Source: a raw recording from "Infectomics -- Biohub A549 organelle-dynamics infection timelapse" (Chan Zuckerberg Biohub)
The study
Live A549 human lung adenocarcinoma cells carrying fluorescent reporters are filmed on Mantis, a combined label-free and light-sheet microscope, with and without virus. With this marker there are 4 uninfected fields (well A4) and 16 fields with Zika virus at MOI 5 (well B4). The collection is an archive of cell and organelle dynamics during infection; nobody chose this recording for what it shows.

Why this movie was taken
It is one uninfected control field; no virus or vehicle was added. Left panel: green = G3BP1 (cytosolic; gathers in stress granules), magenta = pAL17, a viral infection reporter. From general knowledge, not the record, such sensors are anchored in the endoplasmic reticulum and move into the nucleus once the viral protease cuts them. Right panel: label-free phase, same field, one plane. 67 frames, 30 min apart, from about 3 to 36 h after the other wells were infected; 0.227 µm per pixel. Fluorescence is a projection that may miss part of the cells' depth, at gamma 0.7 and fixed contrast; bright parts can saturate. Bleaching, drift and focus are uncorrected. Fields of this well may overlap.

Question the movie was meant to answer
Without virus, how do the cells, the distribution of G3BP1 and the location and brightness of the reporter behave over this period, as a baseline for the infected wells?

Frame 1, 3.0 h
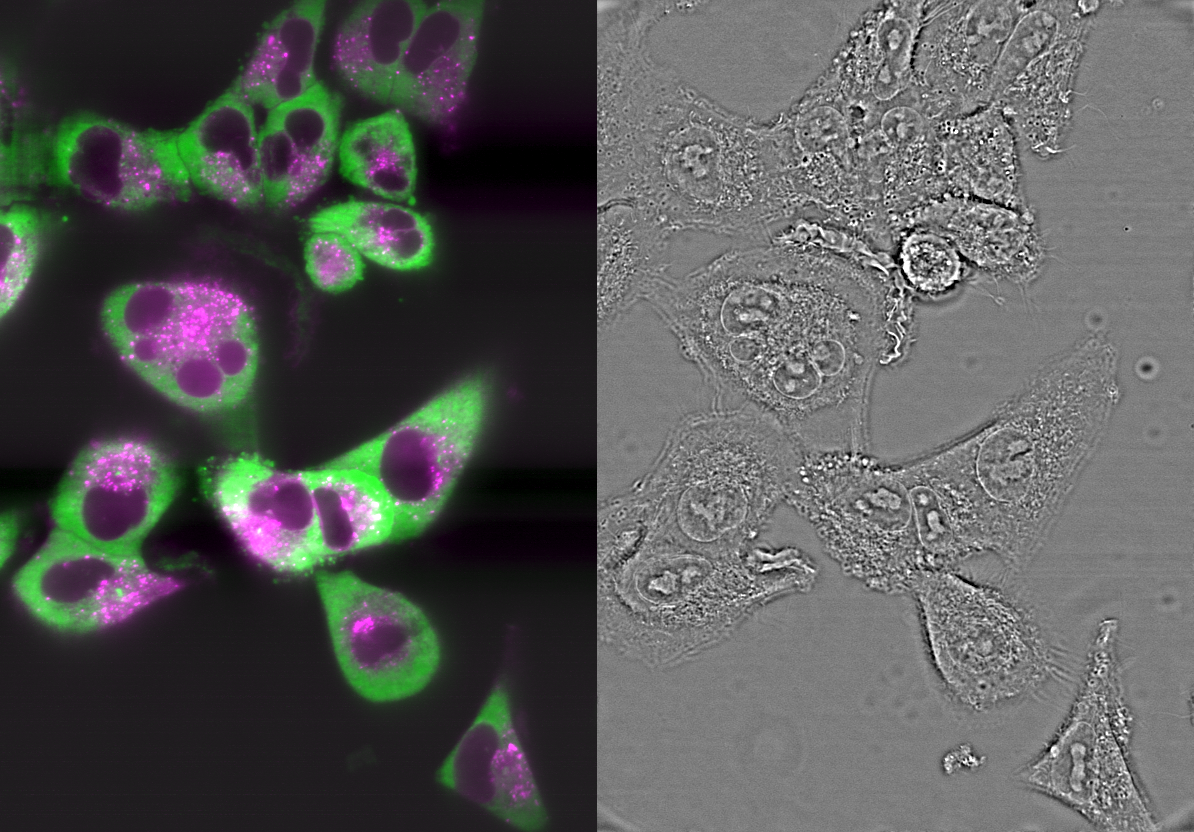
These are A549 lung adenocarcinoma cells, spread singly and in small groups with open space to crawl and divide into. G3BP1 is an RNA-binding protein that normally stays dispersed in the cytosol; when translation initiation stalls and untranslated mRNA accumulates, it condenses with that mRNA into stress granules. The pAL17 reporter is probably held on ER membrane until a viral protease frees it to enter the nucleus. With no virus here, the movie tests how much both signals vary through ordinary growth, movement, division and death.

The cells look largely unstressed. G3BP1 fills the cytoplasm smoothly and is excluded from nuclei, with no field-wide granule formation; the few bright specks, including those at one cell's ruffled or blebbing margin, are not clear stress granules. The reporter remains mostly outside nuclei, but gathers in juxtanuclear puncta rather than a reticular ER pattern, so some is probably in Golgi, endosomes or lysosomes. Its faint nuclear signal sets the baseline against which cleavage must be judged.

Expression differs between neighbours. One large cell contains several unequal nuclei, probably from earlier failed division or chromosome missegregation. A small rounded cell beside the upper group could be entering mitosis or detaching; this frame cannot tell which.

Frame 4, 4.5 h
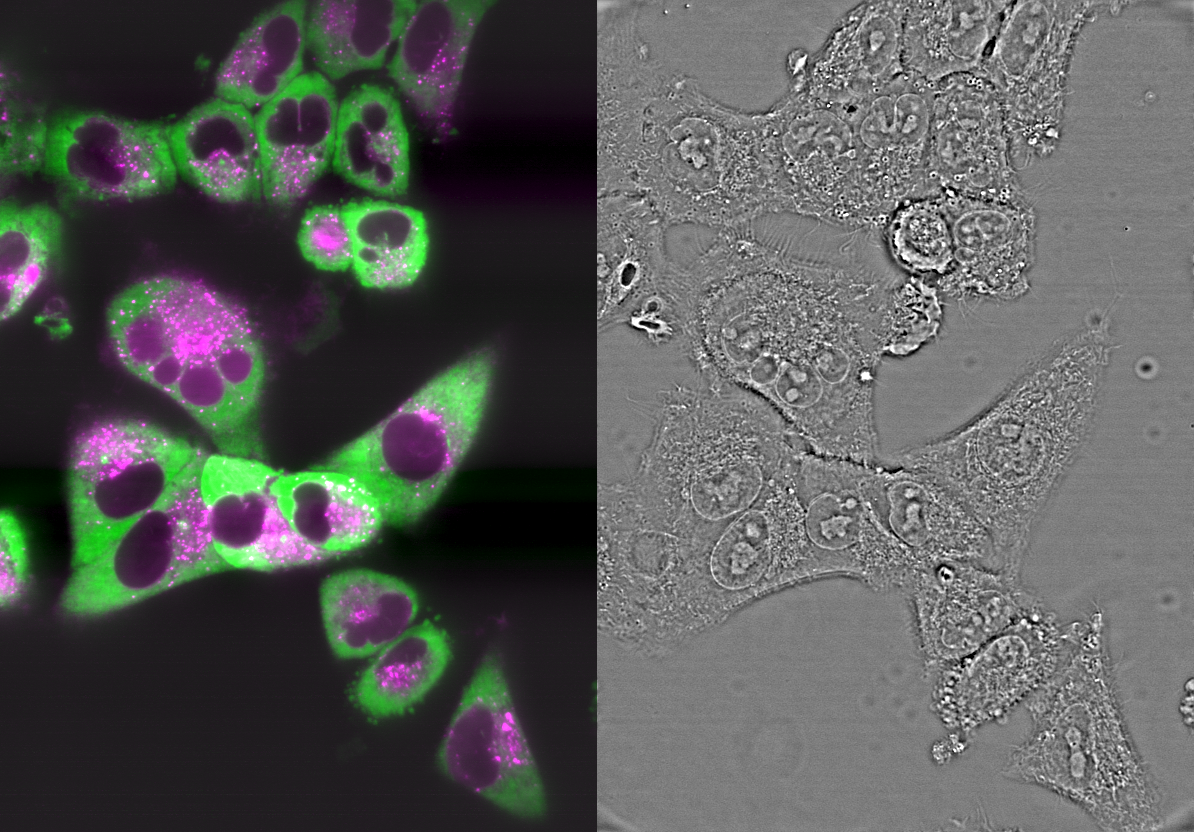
A cell below the central pair divides, showing that a healthy cell can briefly rearrange both signals. By 3.5 h it has rounded up and G3BP1 spreads through most of it, probably because the nuclear envelope has broken down. A dark band across its middle is probably the chromosomes, with reporter puncta gathered on either side, as expected if endomembranes partition toward the spindle poles. By 4.0 h there are two daughters; by 4.5 h both have nuclei that exclude G3BP1, and the reporter lies in puncta beside them. Neither shows clear stress granules.

One daughter now has a blebbed margin, while the central pair has lost its blebs and flattened. That pair may therefore be recent sisters still respreading. The neighbouring lower-left cell advances its margin to meet them.

The small round cell has stayed round for 1.5 h without dividing, so mitosis is less likely than stress or poor attachment. Its central reporter signal could be overlapping cytoplasm in a thick cell, not nuclear entry.

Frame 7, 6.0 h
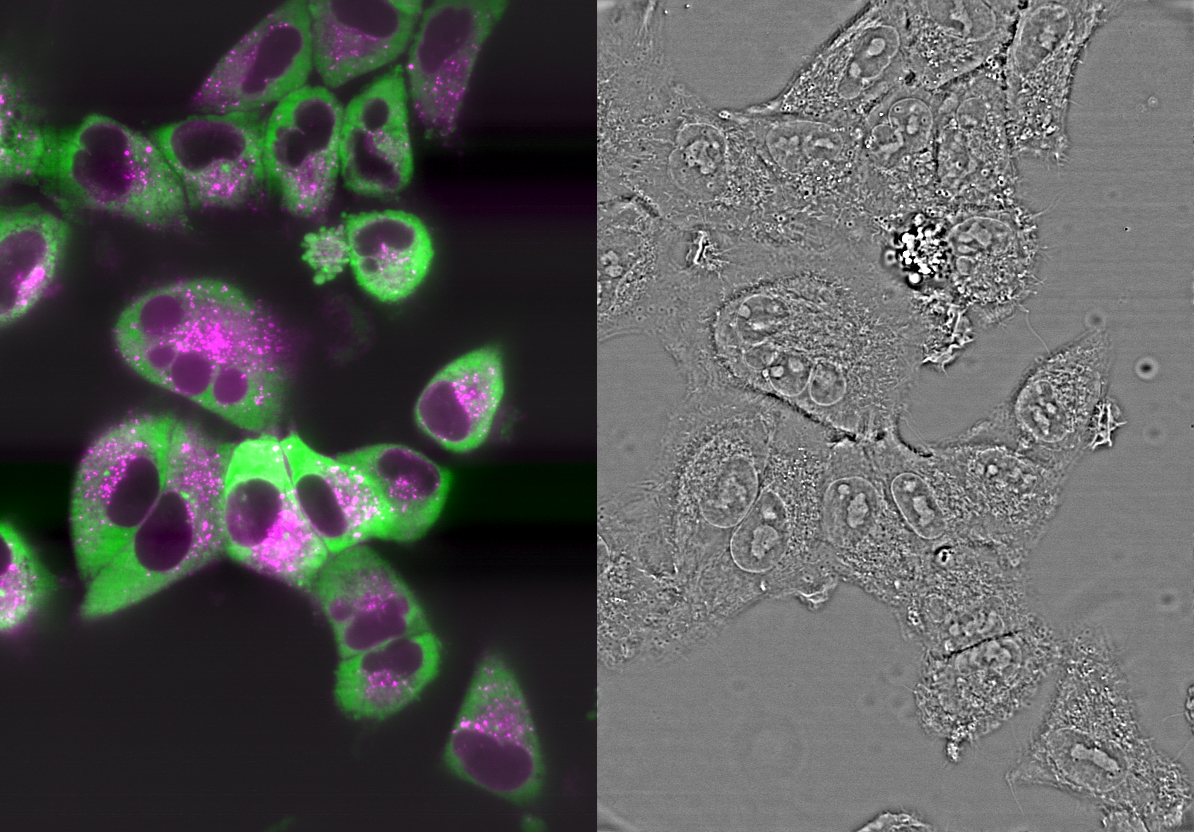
The small round cell dies, probably by apoptosis. It is intact at 5.0 h, but by 5.5 h has broken into large blebs, and by 6.0 h has shrunk to a tight cluster of small ones. In apoptosis, caspases activate ROCK1, and actomyosin contraction drives such blebbing, though no caspase marker confirms it here. The blebs still hold G3BP1, so the plasma membrane has probably not fully ruptured. The strong central reporter signal fades as the cell fragments. Its attached neighbour survives, so uninfected wells have some background death.

The elongated cell beside the central pair divides. At 5.0 h it has rounded up on retraction fibres, with a G3BP1-poor band across its middle, probably the metaphase chromosomes, and scattered reporter puncta. By 5.5 h there are two daughters with re-formed nuclei that exclude G3BP1. Reporter gathers in bright patches against these nuclei, then loosens into puncta by 6.0 h as the daughters spread. G3BP1 stays diffuse in them, without clear stress granules.

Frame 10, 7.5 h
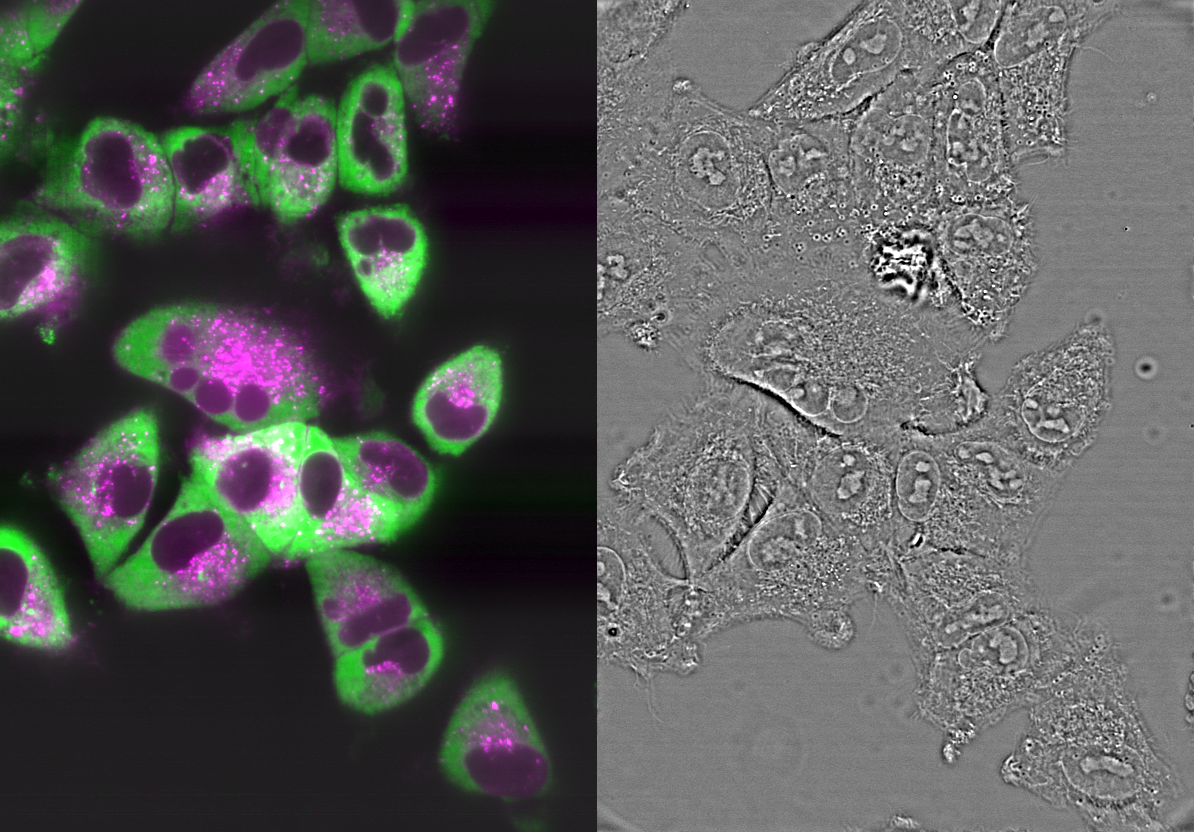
Two flattened neighbours beside the brightest pair pull apart. Until 6.5 h they share a long border, with their nuclei against it and reporter puncta on the far sides. By 7.0 h a cleft opens at one end; by 7.5 h it runs along most of the border and the nuclei have moved apart. Opposing crawling forces and actomyosin tension have probably overcome their cell-cell junctions. In other cells, such contacts can push the nucleus toward the contact and the centrosome and Golgi away from it.

The apoptotic cell keeps compacting, then loses nearly all of both fluorescent signals between 7.0 and 7.5 h. Its phase image smears into broad fringes at the same moment, so it has probably lifted out of the light-sheet volume; membrane rupture with leakage of G3BP1 (secondary necrosis) is possible but less likely.

The multinucleated cell extends a thin, ruffling lamella, and its reporter puncta spread toward it while its nuclei stay at the rear, which suggests polarised crawling. Neither separation nor crawling brings clear stress granules, and the reporter shows no convincing nuclear entry.

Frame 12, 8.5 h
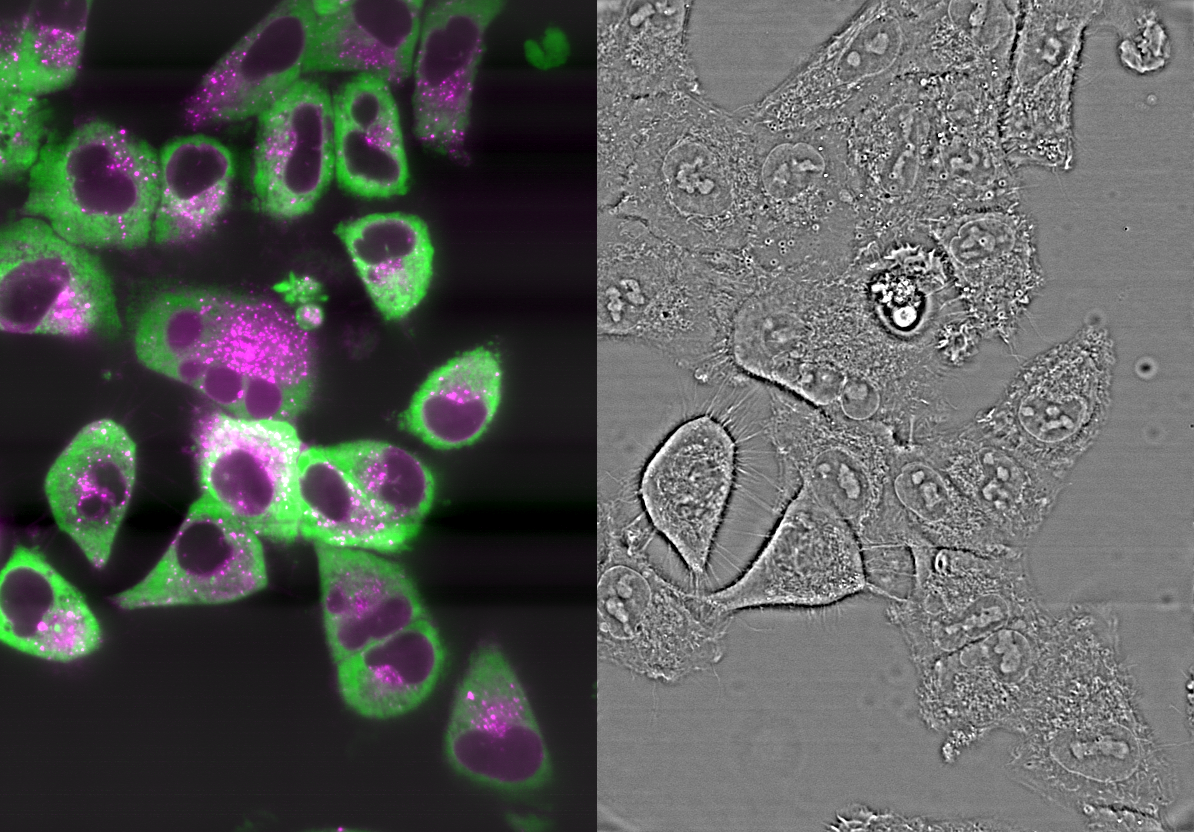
The two neighbours that pulled apart now contract together, most likely rounding up for mitosis. They are still flat at 8.0 h, but by 8.5 h phase shows both with thick, sharp edges and bristling retraction fibres, the adhesive tethers that dividing cells leave behind. Their nucleoli are no longer distinct, as expected if chromosomes are condensing. G3BP1 is still kept out of the lower cell's nucleus, so its envelope is probably intact. The upper-left cell's nuclear region is smaller and uneven, with reporter puncta crowding over it; it may be closer to envelope breakdown, and this should not be read as reporter cleavage. Their matched timing suggests sisters, and their earlier separation may have been the start of this loss of adhesion. Stress-induced contraction remains possible, but G3BP1 forms no clear stress granules.

The apoptotic remnant shows both signals again from 8.0 h, so its membrane still holds G3BP1 and it had only left the light sheet.

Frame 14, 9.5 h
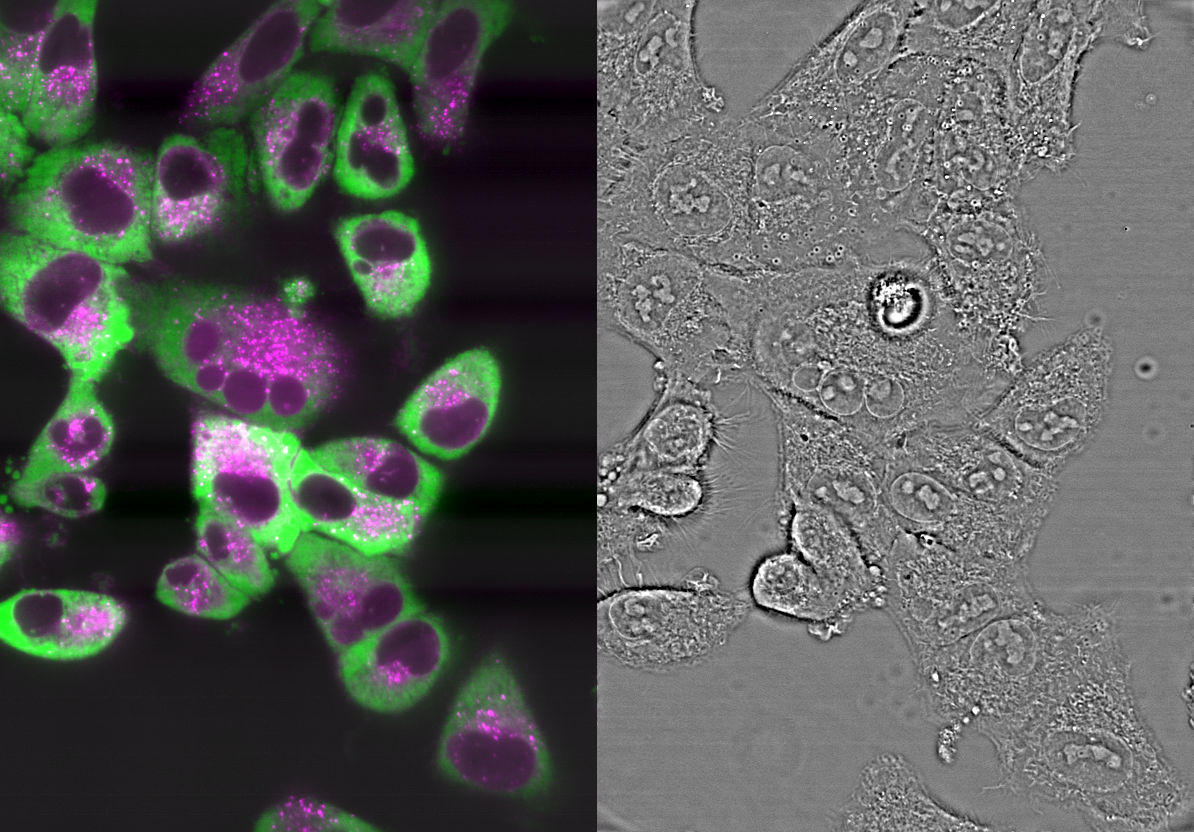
Both contracted neighbours complete mitosis, which settles the question of stress-induced contraction. By 9.0 h each is a sphere tethered by retraction fibres, and G3BP1 spreads through most of the cell, as expected once the nuclear envelope has broken down. A small G3BP1-poor centre in the lower cell is probably chromosomes. Reporter collects into a few large clumps there and smaller puncta in its partner, probably mitotic clustering of endomembranes. By 9.5 h each has produced two daughters whose re-formed nuclei exclude G3BP1, so chromosome segregation, cytokinesis and envelope reassembly fit within about half an hour. The close synchrony strengthens the case that they were sisters.

Reporter lies against and between lobes of the new nuclei, especially in the upper pair; overlap or nuclear folds could mimic entry, so this is not evidence of cleavage. G3BP1 forms no clear stress granules.

The neighbour above extends a G3BP1-filled protrusion to the upper pair, reoccupying space freed by rounding. The apoptotic remnant dims while its phase image turns into a ringed, out-of-focus ball, so it is probably lifting off its neighbours again.

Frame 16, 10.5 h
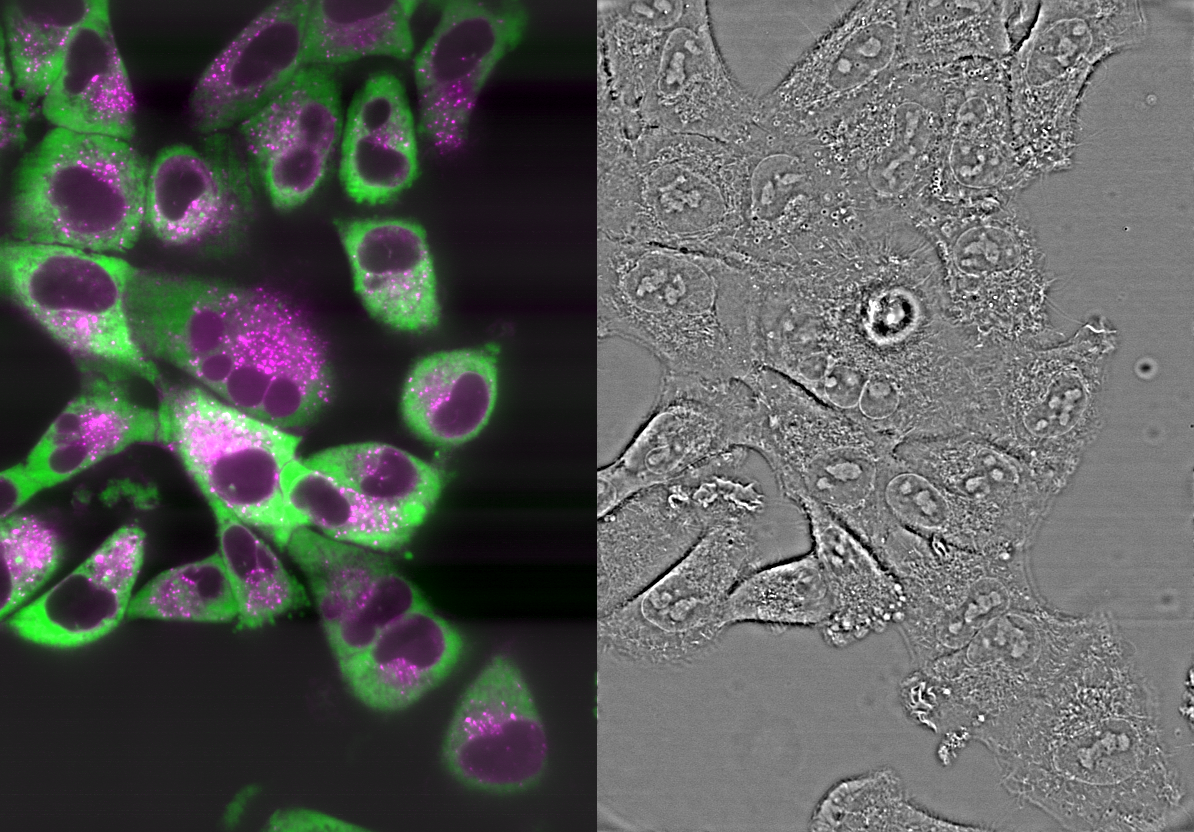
The four new daughters re-attach and spread. In other cells, mitotic exit restores integrin adhesions and actin-driven protrusion. At 9.5 h they are still compact; by 10.0 h the lower pair has become angular, and the upper pair elongates. By 10.5 h the lower pair is flat, one upper daughter reaches the cell above and the brightest cell, and its sister moves largely out of view. The brightest cell also extends a pointed front into this junction.

In that upper daughter, reporter that seemed to sit inside the nucleus now lies beside two unequal nuclear profiles, probably lobes or separate nuclei. This favours trapped or overlapping endomembrane over cleavage.

Crumpled, weakly G3BP1-positive material appears between the pairs by 10.0 h and enlarges. It is probably a ruffle on the lower-left cell's thin lamella, though debris is possible, and is not a stress granule.

The apoptotic remnant is dark in fluorescence, but its phase image is equally blurred into rings, which favours displacement above the light sheet over rupture. G3BP1 elsewhere is mostly diffuse, except for a small focus among the reporter puncta in each of the two lower-left cells.

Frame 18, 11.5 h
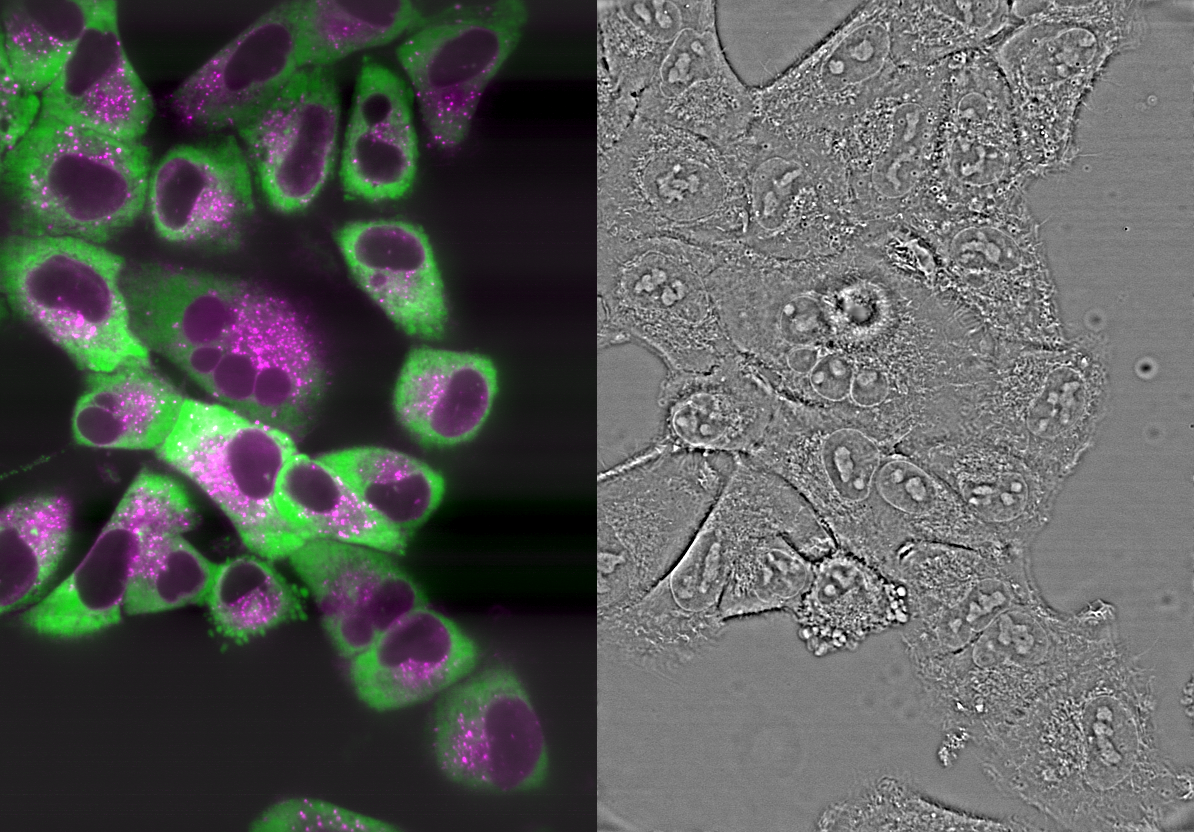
The four new daughters now behave differently, though the same two divisions produced them. In the lower pair, the right daughter contracts and rounds, its few marginal blebs spreading around its edge by 11.5 h. Actomyosin pressure is probably pushing membrane off a weakly attached cortex. Its nucleus still excludes G3BP1 and has not visibly fragmented, and an earlier blebbing pair recovered, so this is not yet apoptosis.

Its sister presses against the lower-left cell. Their reporter puncta look continuous by 11.5 h, but a sharp G3BP1 step persists at their base, favouring overlap over fusion.

The visible upper daughter retracts its tail between 11.0 and 11.5 h, leaving a thin strand toward where its sister went. This is either a retraction fibre or a stretched cytokinetic bridge.

The crumpled material is gone by 11.0 h, which favours a transient ruffle. The refractile remnant, still dark in fluorescence, shifts toward the multinucleated cell's nuclei; its ringed, out-of-focus outline favours a body carried on top over one engulfed. No cell shows clear stress granules or reporter cleavage.

